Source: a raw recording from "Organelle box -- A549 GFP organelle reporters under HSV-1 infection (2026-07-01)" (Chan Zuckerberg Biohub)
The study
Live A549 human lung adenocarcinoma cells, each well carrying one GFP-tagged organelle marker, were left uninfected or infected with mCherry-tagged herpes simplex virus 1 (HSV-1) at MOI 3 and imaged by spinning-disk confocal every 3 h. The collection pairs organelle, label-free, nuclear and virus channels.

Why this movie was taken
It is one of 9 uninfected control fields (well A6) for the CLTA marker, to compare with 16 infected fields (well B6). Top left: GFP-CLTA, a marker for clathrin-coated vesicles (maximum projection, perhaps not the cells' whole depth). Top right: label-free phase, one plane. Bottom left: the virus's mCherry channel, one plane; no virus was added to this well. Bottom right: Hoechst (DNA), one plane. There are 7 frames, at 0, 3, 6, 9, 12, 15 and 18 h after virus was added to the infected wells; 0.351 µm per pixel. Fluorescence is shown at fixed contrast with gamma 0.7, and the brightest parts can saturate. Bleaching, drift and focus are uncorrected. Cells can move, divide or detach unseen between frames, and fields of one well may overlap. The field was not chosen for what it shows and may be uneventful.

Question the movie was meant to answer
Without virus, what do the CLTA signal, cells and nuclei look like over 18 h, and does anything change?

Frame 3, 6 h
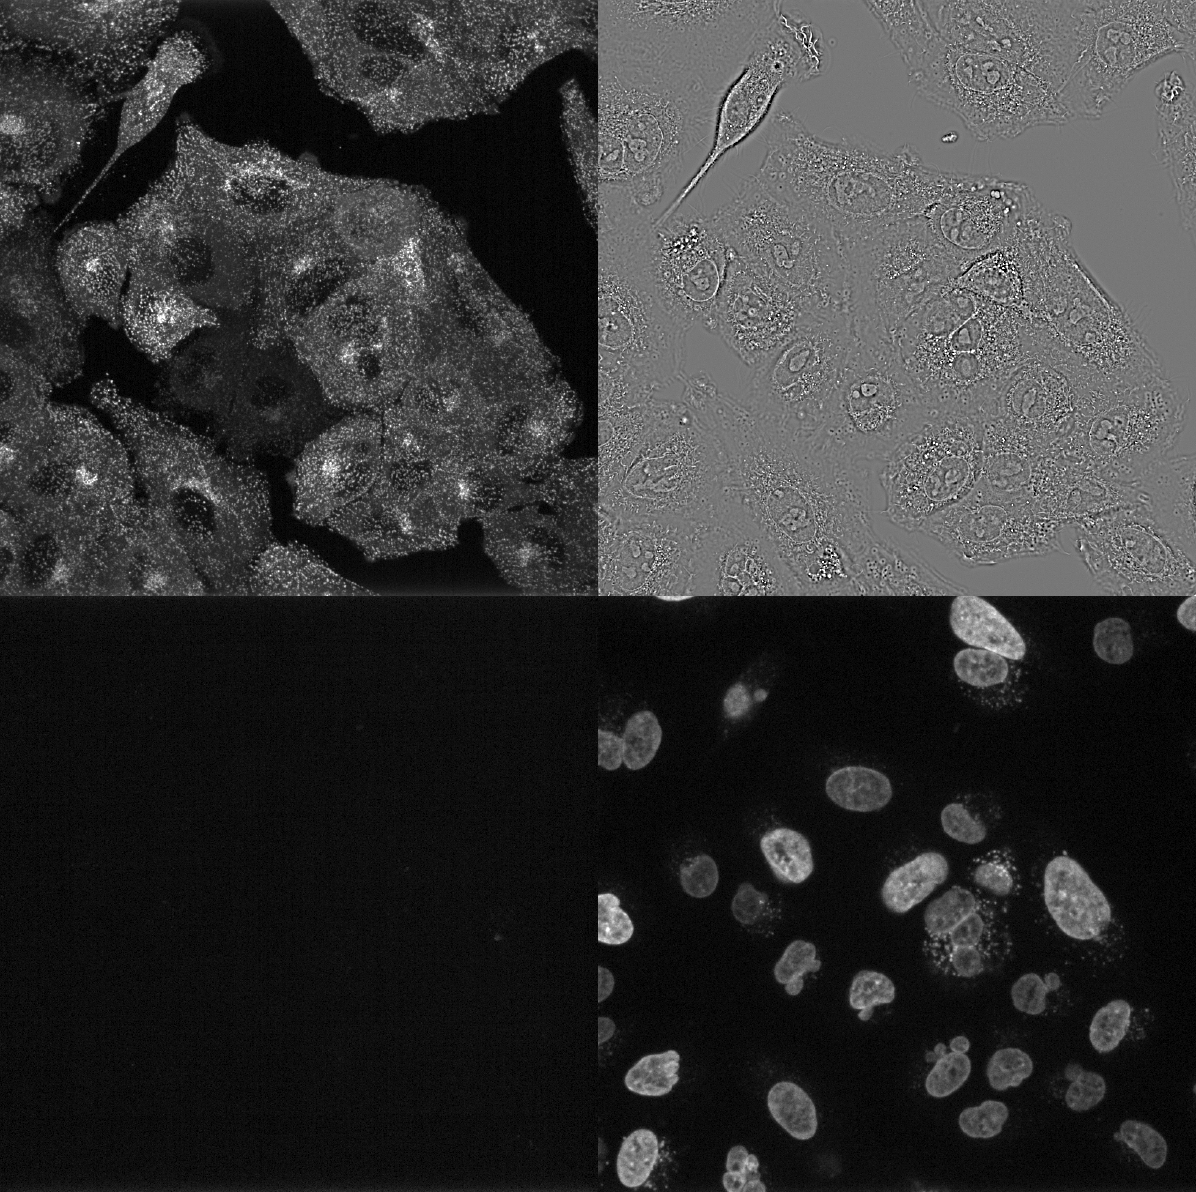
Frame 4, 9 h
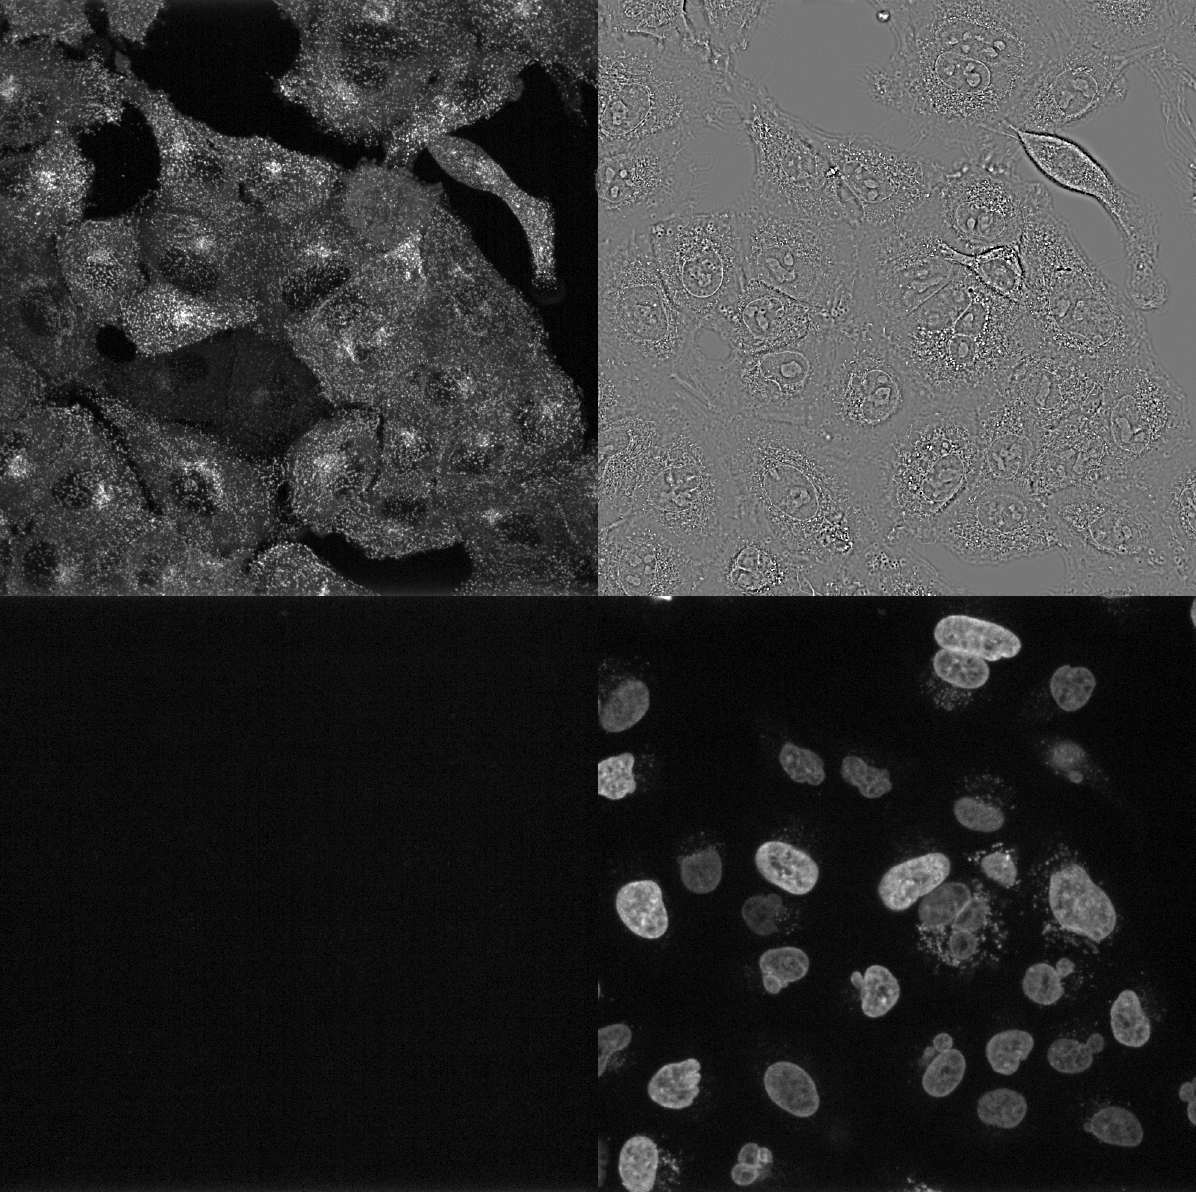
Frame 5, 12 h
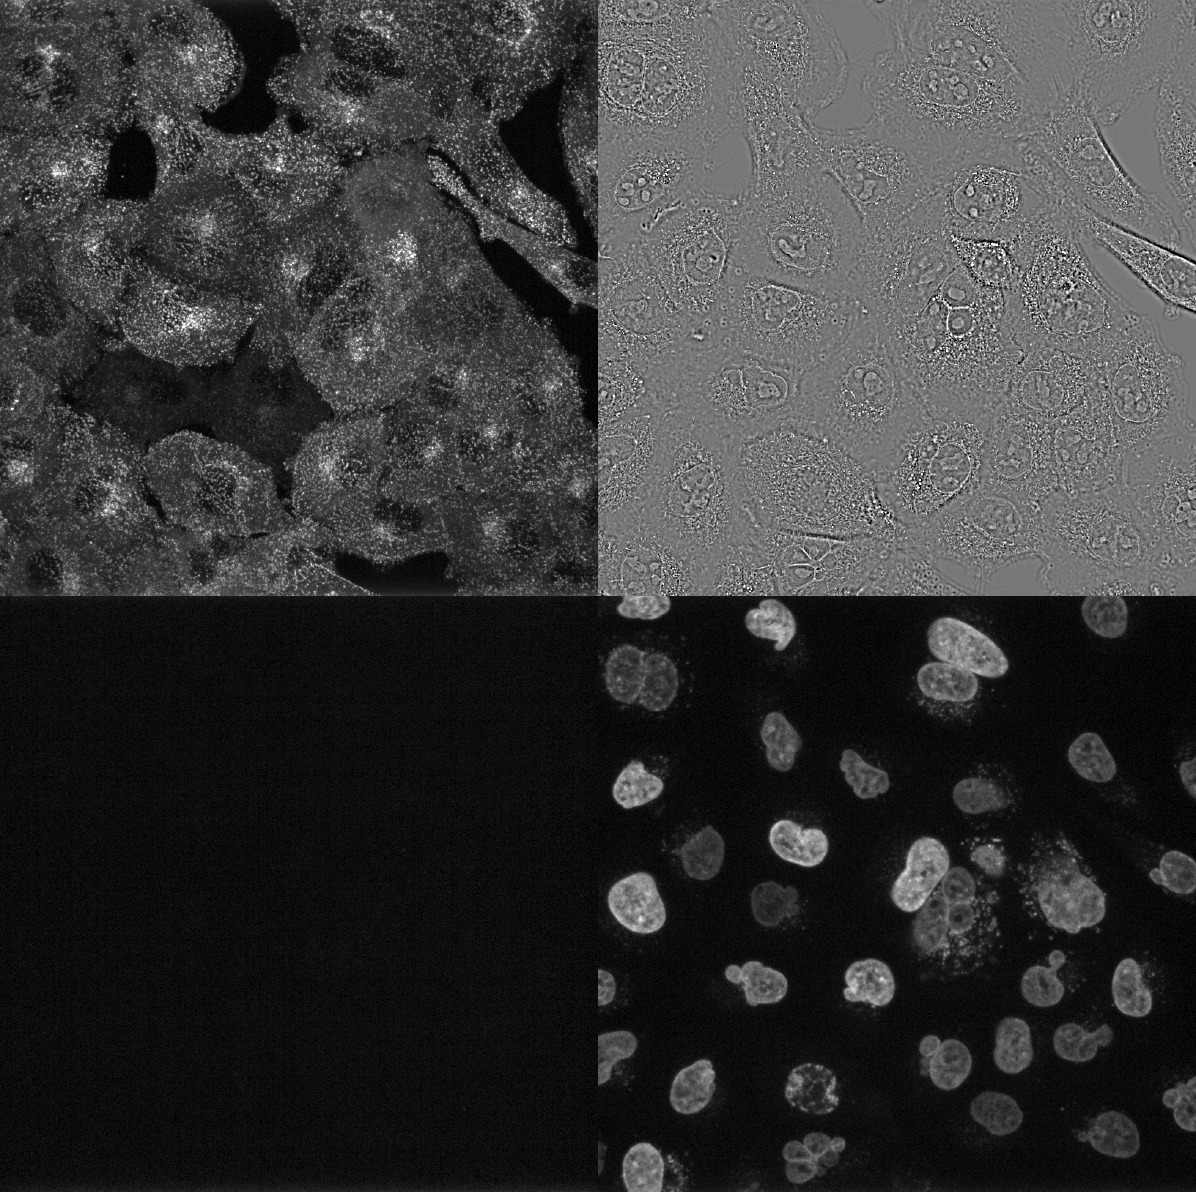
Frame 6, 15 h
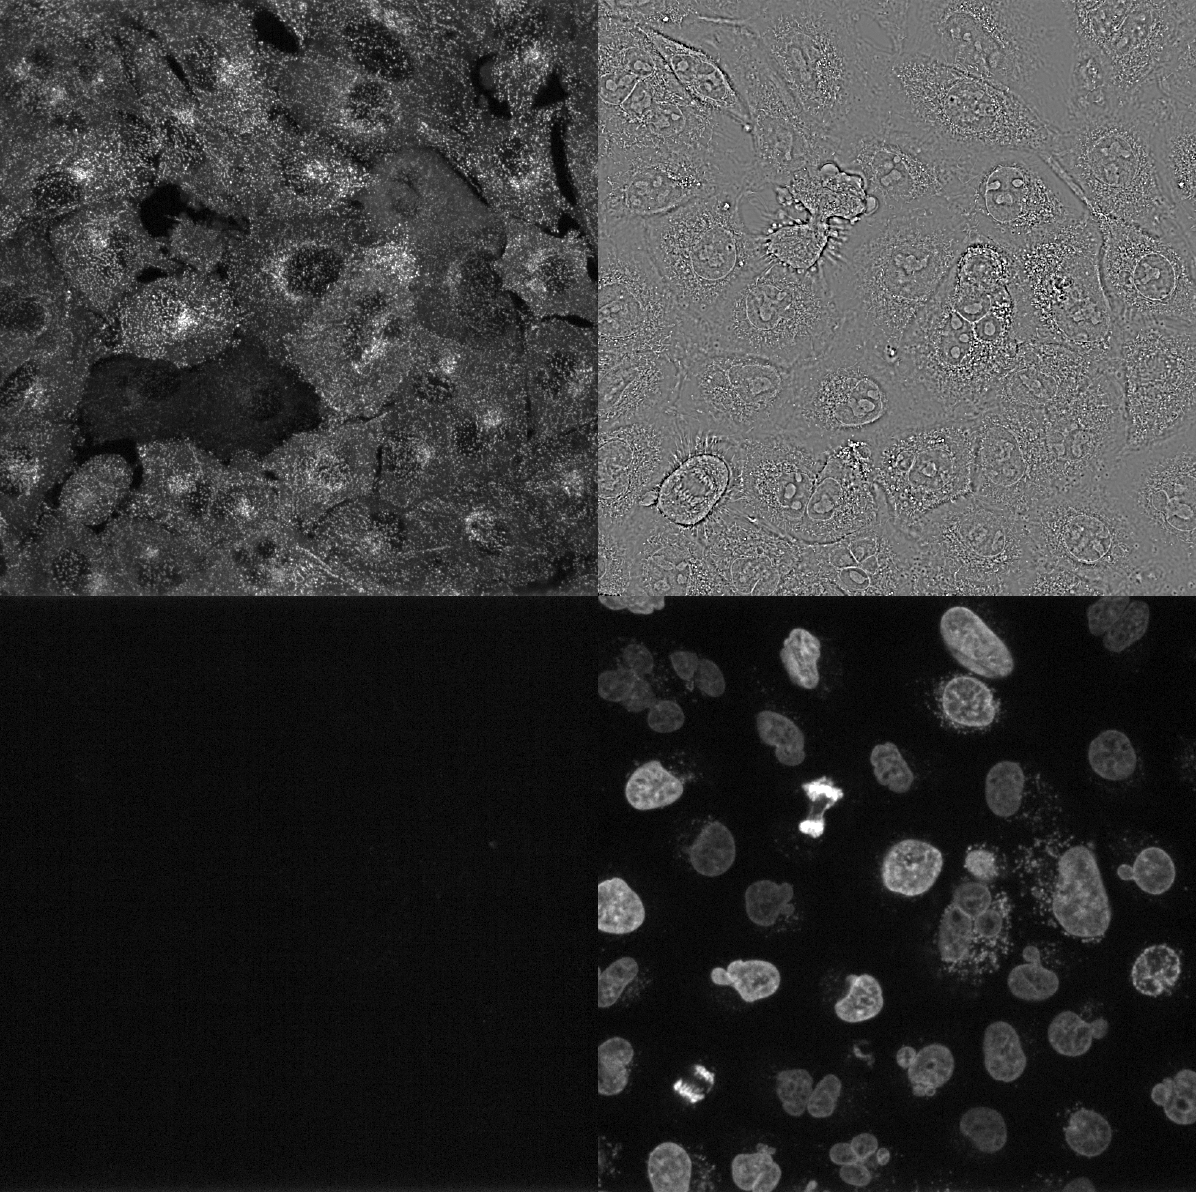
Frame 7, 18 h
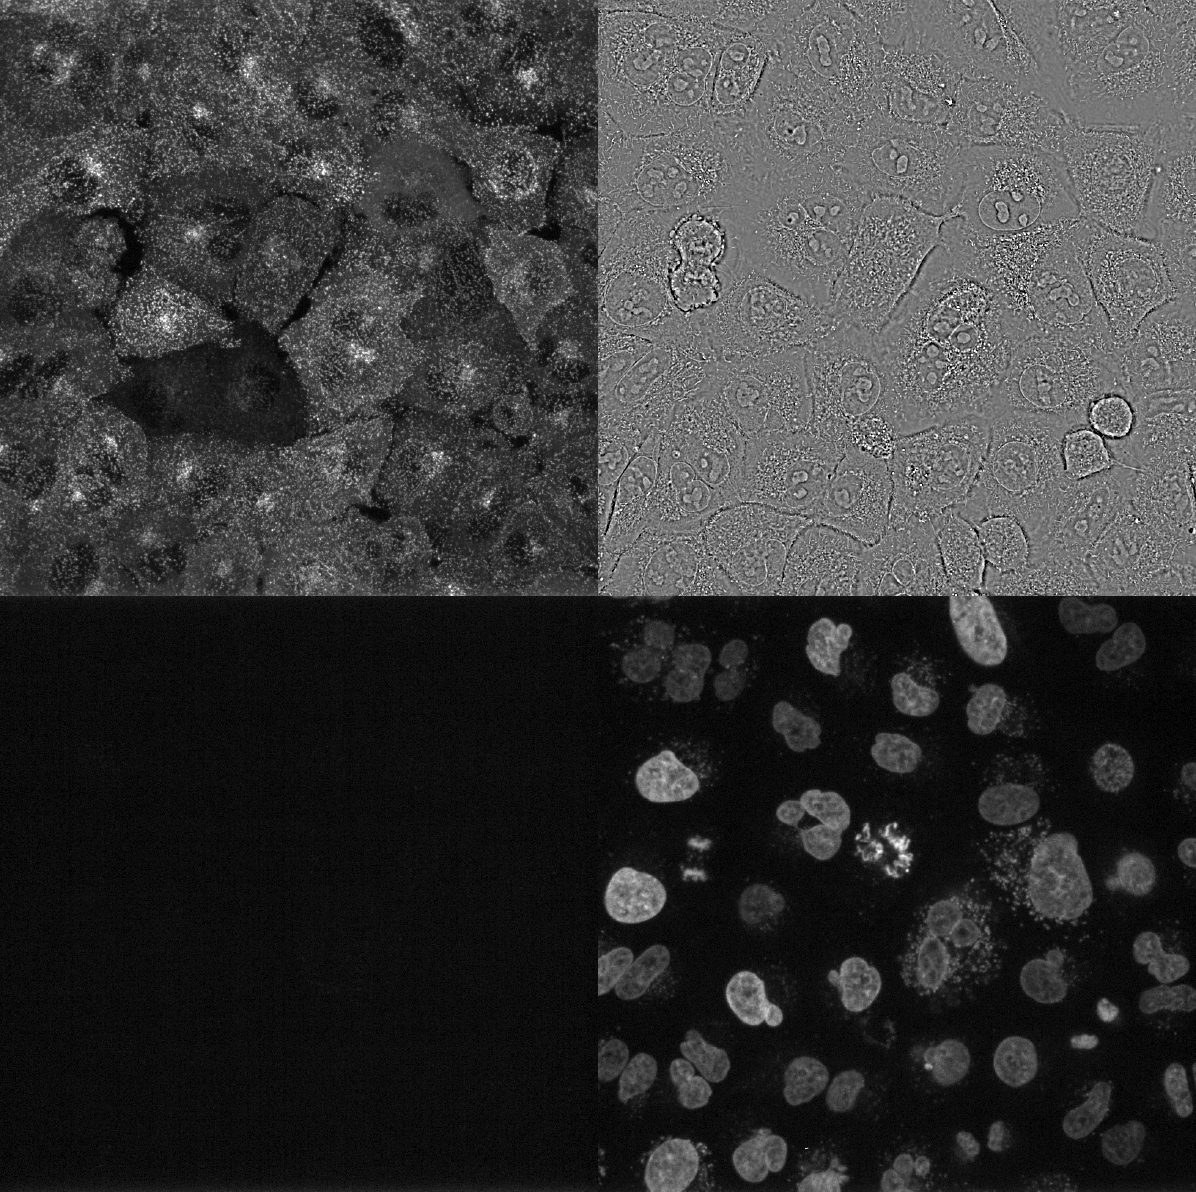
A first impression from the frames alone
A chromatin-bridged cleavage apparently regresses into one cell with two apposed nuclei and a satellite. Seen: at 15 h bright chromatin spans two separating masses in a blebbing, cleaving cell. At 18 h the cell is flat, with closely apposed nuclei, a small satellite and one apparent CLTA patch. Inference: the furrow regressed around the bridge and the cell now has doubled DNA. If so, one uninfected event produced both a binucleate cell and a micronucleus, which would help explain the abnormal nuclei already present at 0 h. Caveat: with no membrane marker and a 3 h gap, two tightly joined daughters are not excluded.

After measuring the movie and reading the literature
Possible failed division around a DNA bridge
One uninfected lung cancer cell was splitting with DNA stretched across the gap, and three hours later a flat, joined three-part nucleus lay in its place, most likely because the split reversed, although no cell-membrane marker was there to prove it.

The test that would settle this, a membrane or midbody marker filmed between 15 and 18 h, does not exist here. What follows is one event in one cell.

A dividing cell normally pulls its chromosomes apart and closes a furrow between them. At 12 h this cell has one large nucleus. At 15 h two condensed masses are still joined by two chromatin strands, filling the roughly 6 µm neck of a blebbing, two-lobed cell. At 18 h a flat cell lies there with one connected Hoechst contour in three bodies, 15.4, 13.6 and 9.6 µm across. The satellite is a joined lobe with a nucleolus, not a separate micronucleus. Drift is too small to explain this.

Whether it is one cell must be inferred. It has one strong CLTA patch, 9.5 SD, beside the cleft between its nuclear bodies. Of seven other presumed daughter pairs, five show two strong patches, one shows two weak ones and one shows only one. The cue is fallible: one of the five pairs faded below threshold three hours later, and 39 of 131 single-nucleus observations had no strong patch. Three other tests do not discriminate. Contact between nuclei is shallower than in the control daughters (0.87 against 0.61), but other touching pairs span 0.72-1.50. Control daughters also lack a visible border. A completed division conserves Hoechst as this one does. I put furrow regression at about 68%, a still-open chromatin-filled canal at 17%, and two daughters with one weak patch at 12%.

The display could mislead in limited ways. Hoechst is a single plane, so projection did not create the bridge, but optical thickness and reduced image size could hide a narrow gap at 18 h and make totals approximate. CLTA is a maximum projection, which can merge overlapping cells or miss a patch outside its depth. The raw 3D stacks were not available to me.

The claim that such events explain abnormal nuclei at 0 h is unsupported. Those nuclei predate the movie, and a lobed daughter also came from a nearby unbridged division. The full sequence was found in 0 of 4 other movies; one control figure has a thin thread with unseen outcome.

No paper accompanies the record. Regression around persistent anaphase bridges, giving binucleate cells with linked nuclei, is documented in human epithelial cells (PMC3343085). Hoechst-derived dye plus light can cause bulky bridges (PMC10509460). The two bridged figures here are the brightest of 11, too few to assign a cause. This is a probable single example of a known failure.

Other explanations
1. Two daughters still joined by an open, chromatin-filled canal, abscission delayed, nuclei drawn together: about 17%. For: at most about 3 h after the bridged figure; published bridge-linked binucleation took 4.6-12 h after anaphase onset. Against: no neck visible, flat cell, one patch in the cleft.

2. Two separate or tightly joined daughters, one with a weak patch, nuclei overlapping within optical resolution: about 12%. For: 39 of 131 single-nucleus observations lack a strong patch; one other presumed pair has one patch; touching pairs elsewhere show equally shallow contact. Against: third lobe and both large bodies form one contour; single patch lies in their shared cleft.

3. Identity swap in the 3 h gap: about 3%. For: no intermediate frame. Against: small drift and same position.

Cause of the bridge: spontaneous instability, pre-existing high ploidy, or Hoechst/light damage; not separable. The two bridged figures have the highest Hoechst of 11 division figures (828 and 1143; others about 115-690; two A_6_6 figures may be one pair seen twice), but n=2 and Hoechst brightness mixes dye retention with ploidy.

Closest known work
PMC3343085 (opened at passages): nearest. H2B-GFP live imaging of human mammary epithelial cells; persistent anaphase bridges leave furrow ingression intact and later cause regression and binucleate polyploid cells, some nuclei still linked by a chromatin string. Same: bridge, ingressed furrow, linked nuclei. Differs: telomere-dysfunctional HMEC, dense sampling, 4.6-12 h after anaphase onset. Left as new: only one probable example in A549 GFP-CLTA cells, with the CLTA patch as a weak cell-number cue.

PMC8699595 (opened at passages): review; unresolved bridges lead to breakage or tetraploidy by furrow regression.

PMC5192180 (opened at passages): DLD1 cells; DNA bridging in cytokinesis and binucleate outcome scored live; engineered Aurora B and PKCε inhibition.

PMC10509460 (opened at passages): SiR-Hoechst plus light gives bulky anaphase bridges obstructing cytokinesis in four human lines; cites Hoechst phototoxicity. Differs: other dye and light, not A549.

PMC2851613 (opened at passages): HeLa; micronuclei and nuclear buds from bridges.

PMC10822581 (abstract only): toroidal nuclei as an instability marker; loose resemblance.

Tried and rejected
CLTA profile as a border test: too punctate, missed a known edge. Hoechst conservation as proof of one cell: a control division conserves it too. Contact depth as proof: other touching pairs overlap its range. Line profile for thin bridges in 10 other figures: noise level, and it misses the A_6_7 thread visible by eye, so it is no evidence of absence. Random-disc null (209 of 400 discs with no patch above 5 SD): replaced by the nucleus-based baseline of 39 of 131. The A_6_1 dumbbell nucleus as a second failure: it appears to be one lobed daughter of a division giving two nuclei, each with a patch by eye.

